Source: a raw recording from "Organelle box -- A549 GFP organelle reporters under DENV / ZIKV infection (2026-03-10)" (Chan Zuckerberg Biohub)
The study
Live A549 human lung adenocarcinoma cells, each well carrying one GFP-tagged organelle marker, were imaged in 3D every 6 h on a spinning-disk confocal in two uninfected wells, one Dengue-infected well and one Zika-infected well.

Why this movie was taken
It is one field of many in a survey of organelle reporters under infection, not chosen for what it shows. It comes from Zika well D4 (16 fields with this marker); comparison fields are Dengue well C4 and uninfected wells A4 and B4. Left: GFP-tagged SLC3A2, a plasma membrane marker, as the archive's maximum projection, which may not span the whole cell depth (gamma 0.7, fixed contrast; brightest parts can saturate). Right: label-free phase, one plane, reconstructed from brightfield. Scale 0.353 µm per pixel. Four frames, at 0, 6, 12 and 18 h after the first; filming began a few hours after virus was added, exact delay and dose not given. No channel reports which cells are infected. Cells can move, divide or detach unseen between frames. Bleaching, drift and focus are uncorrected; fields of one well may overlap and are not independent replicates.

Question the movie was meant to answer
Do the SLC3A2-GFP signal, cell shape or cell number change over 18 h in a Zika-infected well, and does any change differ from that in uninfected wells?

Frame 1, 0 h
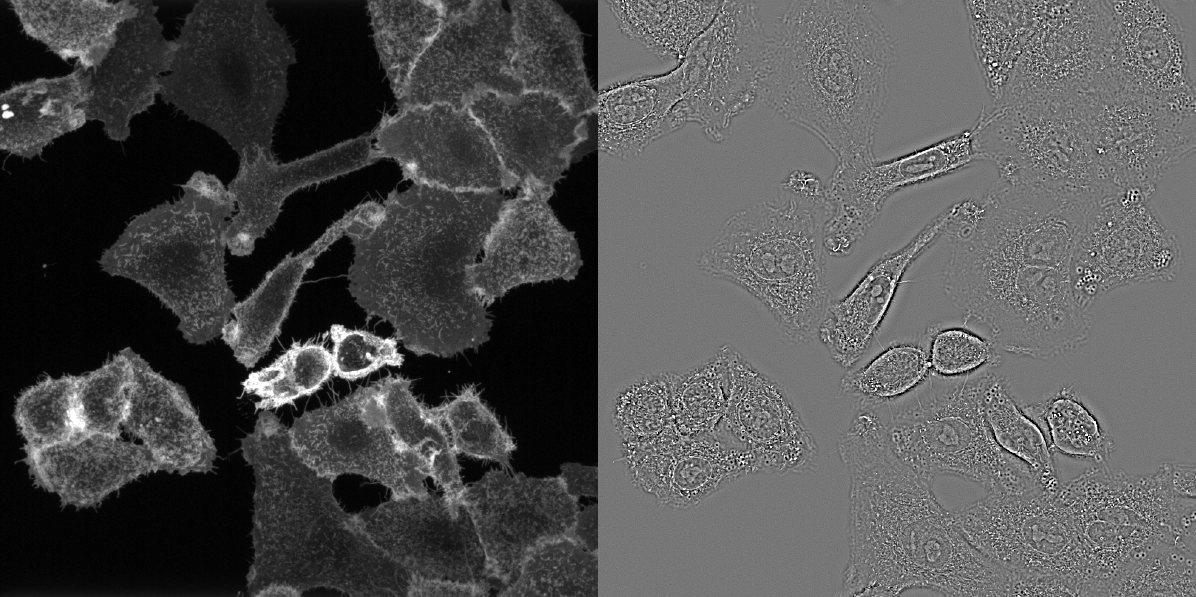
These A549 cells, an epithelial line from lung adenocarcinoma, carry GFP on SLC3A2 (CD98hc), the single-pass glycoprotein that partners transporters such as LAT1 and xCT, brings them to the cell surface, and also supports β-integrin signalling. It is made in the ER and passes through the Golgi, so its surface pool reflects synthesis, export, endocytosis and recycling. Zika virus is known to replicate on remodelled ER membranes and bud into the ER, which could disturb that traffic; cell rounding and death usually come later. The movie asks whether marker, shape or number changes over 18 h.

At this first time point the population is subconfluent and mostly well attached. SLC3A2 outlines the cells and decorates short surface ridges, probably microvilli, along with filopodia or retraction fibres at free edges. Contacts look brighter where membranes overlap or stand upright in the projection. Flat cells are dim, whereas two compact, adjoining cells are very bright and strongly refractile; they are probably daughters respreading after division, with membrane folded into a small area, although higher expression or early stress could look similar. One large, spread cell appears to contain two nuclei. Widespread cytopathic damage is absent, but this does not show which cells are infected.

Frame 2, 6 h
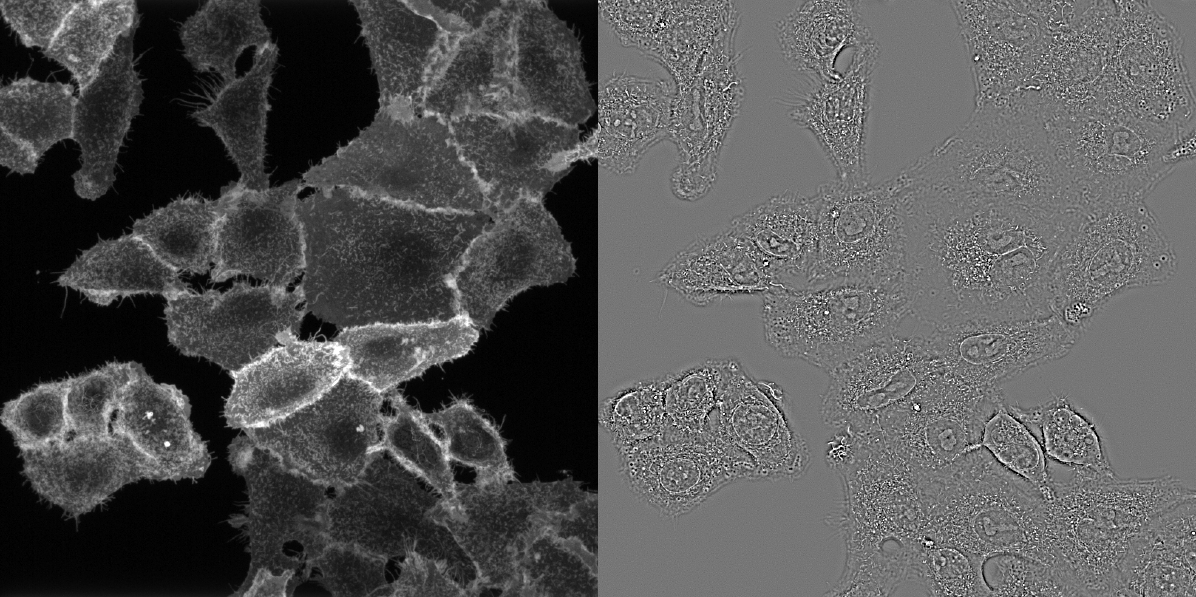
The bright pair has respread, which strengthens the reading that they were recent daughters rather than dying cells. Two flat, adjoining cells now occupy their place, with the SLC3A2 signal lower over their bodies but still above most neighbours. Spreading over a larger area probably unfolded and thinned the membrane stacked in projection, so the dimming need not mean loss of protein; their remaining brightness could reflect thickness or expression.

Elsewhere, cells migrated and spread into open space. The spindle-shaped cells are no longer seen in that form, and polygonal cells now meet the binucleate cell along bright, continuous borders. Two smaller cells at the free edge may come from an unseen division, but 6 h gaps prevent firm lineage tracing. In the binucleate cell, granules look more concentrated around the nuclei; infection is one possible cause, but ordinary organelle rearrangement is another. Surface SLC3A2 and microvilli-like ridges persist, with no widespread rounding or detachment, so no Zika-specific effect is evident.

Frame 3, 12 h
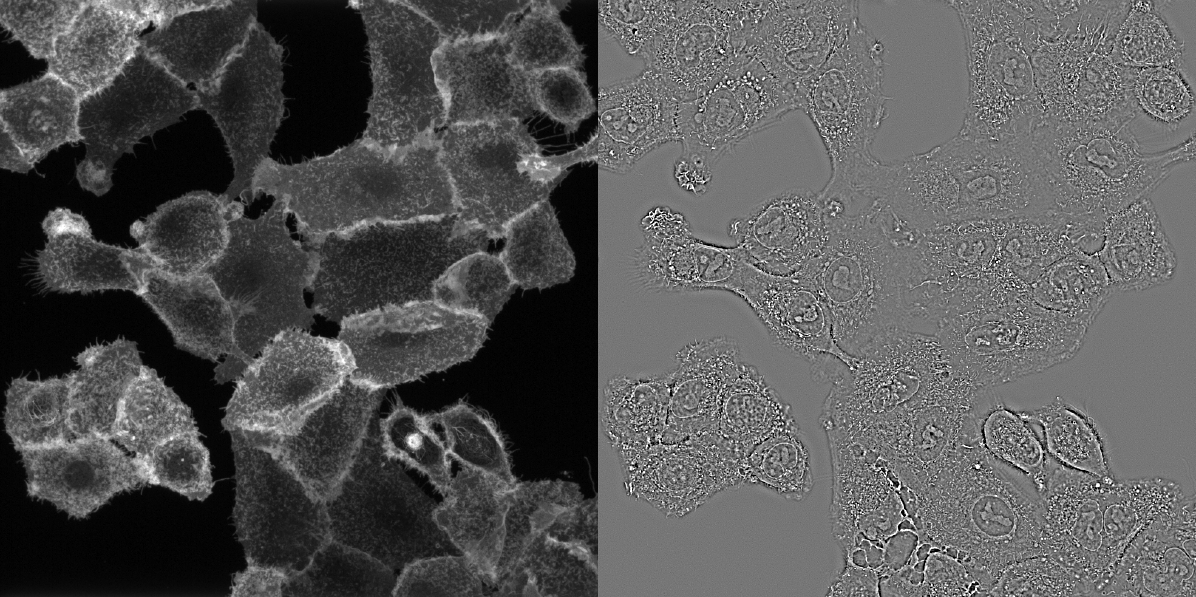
The population is dividing as well as rebuilding contacts: compact new cells have appeared in the lower-left island (four cells to five), beside a flatter neighbour in the upper-right group, and next to the binucleate cell, all probably from divisions in the 6 h gap. The two cells that stood apart near the upper edge have joined the neighbouring island, while the central-left group has loosened. There one cell has drawn up into a dome with two small membrane knobs, and another carries a dense, granular, SLC3A2-rich lobe. These could be retracting protrusions, ruffles or early stress blebs.

At the lower edge, sharply outlined, granule-free pockets now run along cell borders and beside nuclei, while SLC3A2 stays continuous over them. Open gaps between cells nearby at 6 h have closed, so medium may be trapped beneath or between overlapping cells; Zika can also cause ER-derived vacuoles in human cells [PMC6971992], and one phase plane cannot distinguish these. One of the two small, compact, refractile cells near the lower right has a bright SLC3A2 spot, possibly an endocytic compartment or adherent debris; a cell in the lower-left island had similar spots at 6 h.

In the binucleate cell the nuclei have moved apart and granules are spread more widely, which favours ordinary rearrangement. Most cells remain attached with surface SLC3A2, so nothing here is specific to Zika.

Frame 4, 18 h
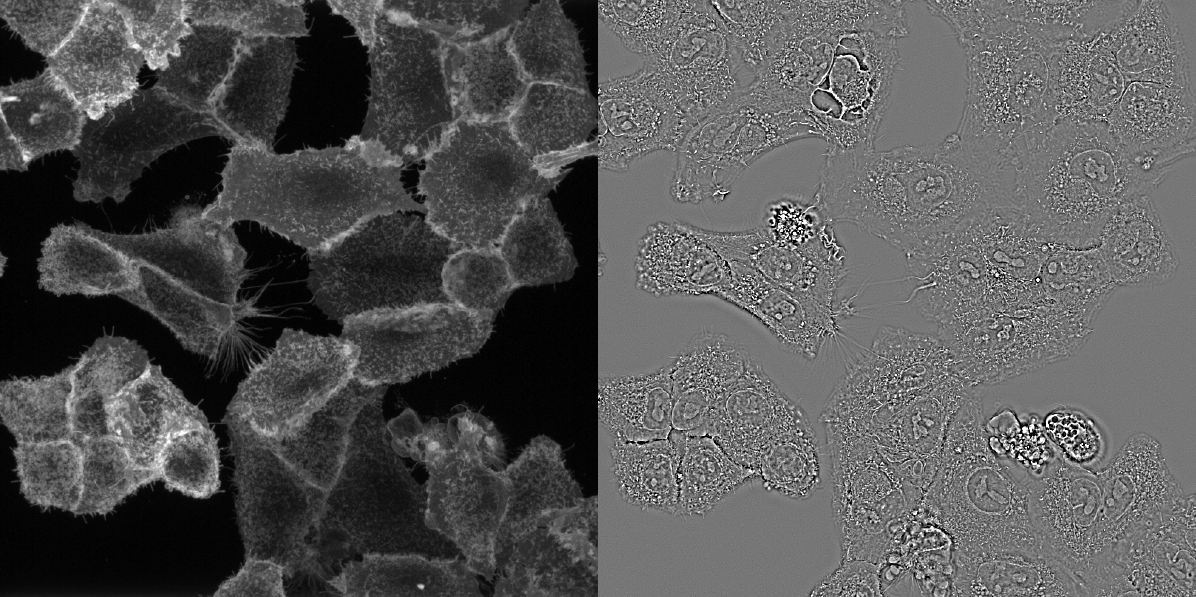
A few cells now appear to be dying while most stay attached. The two compact cells near the lower right have become dense, granular, blebbed bodies, consistent with apoptosis or secondary necrosis. Their SLC3A2 is broken up more than lost, outlining blebs as thin shells and collecting in patches. At the lower edge, the pockets seen at 12 h have given way to a disorderly cluster of round vesicles where a cell had lain; a gap fringed with SLC3A2-coated fibres has opened beside it, so this cell has probably died or collapsed too.

The domed cell is no longer recognizable, and a granular body about 16 µm wide sits where it stood, probably its remains; debris that landed on a respread cell is possible. The dense lobe on its neighbour has resolved, so that was probably a retracting or ruffling edge.

This group has separated from the central island, probably because the flat bridging cell pulled back, and SLC3A2-coated retraction fibres up to about 25 µm long span the new gap where adhesions held. In the lower-left island one cell has been replaced by two half-sized neighbours sharing a new straight border, making six, so division continues beside death.

Sharp phase pockets now also surround a nucleus in an upper cell, with SLC3A2 continuous over them. Zika can cause vacuolation and apoptosis, but no label here shows which cells are infected, so neither can be attributed to it. Surface SLC3A2 persists in most cells.

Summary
SLC3A2 is made in the ER, exported through the Golgi, and kept at the A549 surface by balanced delivery, endocytosis and recycling. There it supports amino acid transport and integrin signalling. Zika replicates on remodelled ER membranes, so infection could disturb this supply. At 0 h, SLC3A2 coated contacts, ridges and filopodia of a mostly attached, subconfluent population; two compact, very bright cells were probably new daughters. By 6 h they had roughly doubled in area and dimmed, as expected when folded membrane spreads, and neighbours had formed longer contacts. By 12 h, three compact new cells suggested divisions, some contacts had loosened, one cell had domed, and sharp phase pockets had appeared at the lower edge. By 18 h, the two compact cells near the lower right had become blebbed bodies with fragmented SLC3A2, a third granular body lay where the domed cell had been, and a vesicle cluster beside a new gap had replaced the lower-edge pockets. The lower-left island meanwhile grew from four cells to six. Most cells stayed spread, with surface SLC3A2.

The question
This movie answers partly. Signal: most cells kept surface SLC3A2, and the median within cell-covered area changed little (about +12% from 0 to 18 h; +10 to +17% in three uninfected fields, -10% and +2% in two other Zika fields). The clearest changes were the bright pair dimming steadily to 18 h and fragmented signal in dying cells. Shape: cells spread, migrated and retracted, with local doming, phase pockets and blebbing. Number: about four cells were gained by probable division from 6 to 18 h, and three or four probably died, but traffic across the edges prevents a net count. Cell-covered area rose 1.16-fold here, and 1.16- and 1.38-fold in the other Zika fields, against 1.6- to 1.7-fold in the uninfected ones. Slower gain and scattered death may therefore differ from controls, but this field began denser than the uninfected ones, fields are few and may overlap, and an uninfected field also held a rounded, blebbing body. No label identifies infected cells, and in other work a low Zika dose did not reduce wild-type A549 confluency over six days [PMC7349056], so nothing can be attributed to Zika.

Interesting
1. The two adjoining cells that died by 18 h seem to be the pair already compact and refractile at 0 h. Long-lasting poor spreading may precede death, or they may be sisters sharing a fate. Identity is fairly secure, cause unknown. Minute-scale imaging with a caspase reporter and Zika envelope staining, in infected and uninfected wells, would test this.

2. Granule-free phase pockets at the lower edge (12 h) and around one upper nucleus (18 h) lie under continuous SLC3A2; those at the lower edge were followed by collapse. Similar pockets were seen at 18 h in two other Zika fields but not in three uninfected fields, which is a lead rather than proof. They could be ER-derived vacuoles, or fluid trapped beneath or between cells; I cannot choose. ER and endosome markers, extracellular dye and z-stacks, scored blind across wells, would separate these.

3. The separating cells left long SLC3A2-coated fibres at 18 h. They are very probably retraction fibres; whether SLC3A2 helps retain integrin adhesions there is speculative. Active β1-integrin and paxillin staining, with SLC3A2 knockout and rescue by a mutant defective in integrin binding, would test that.

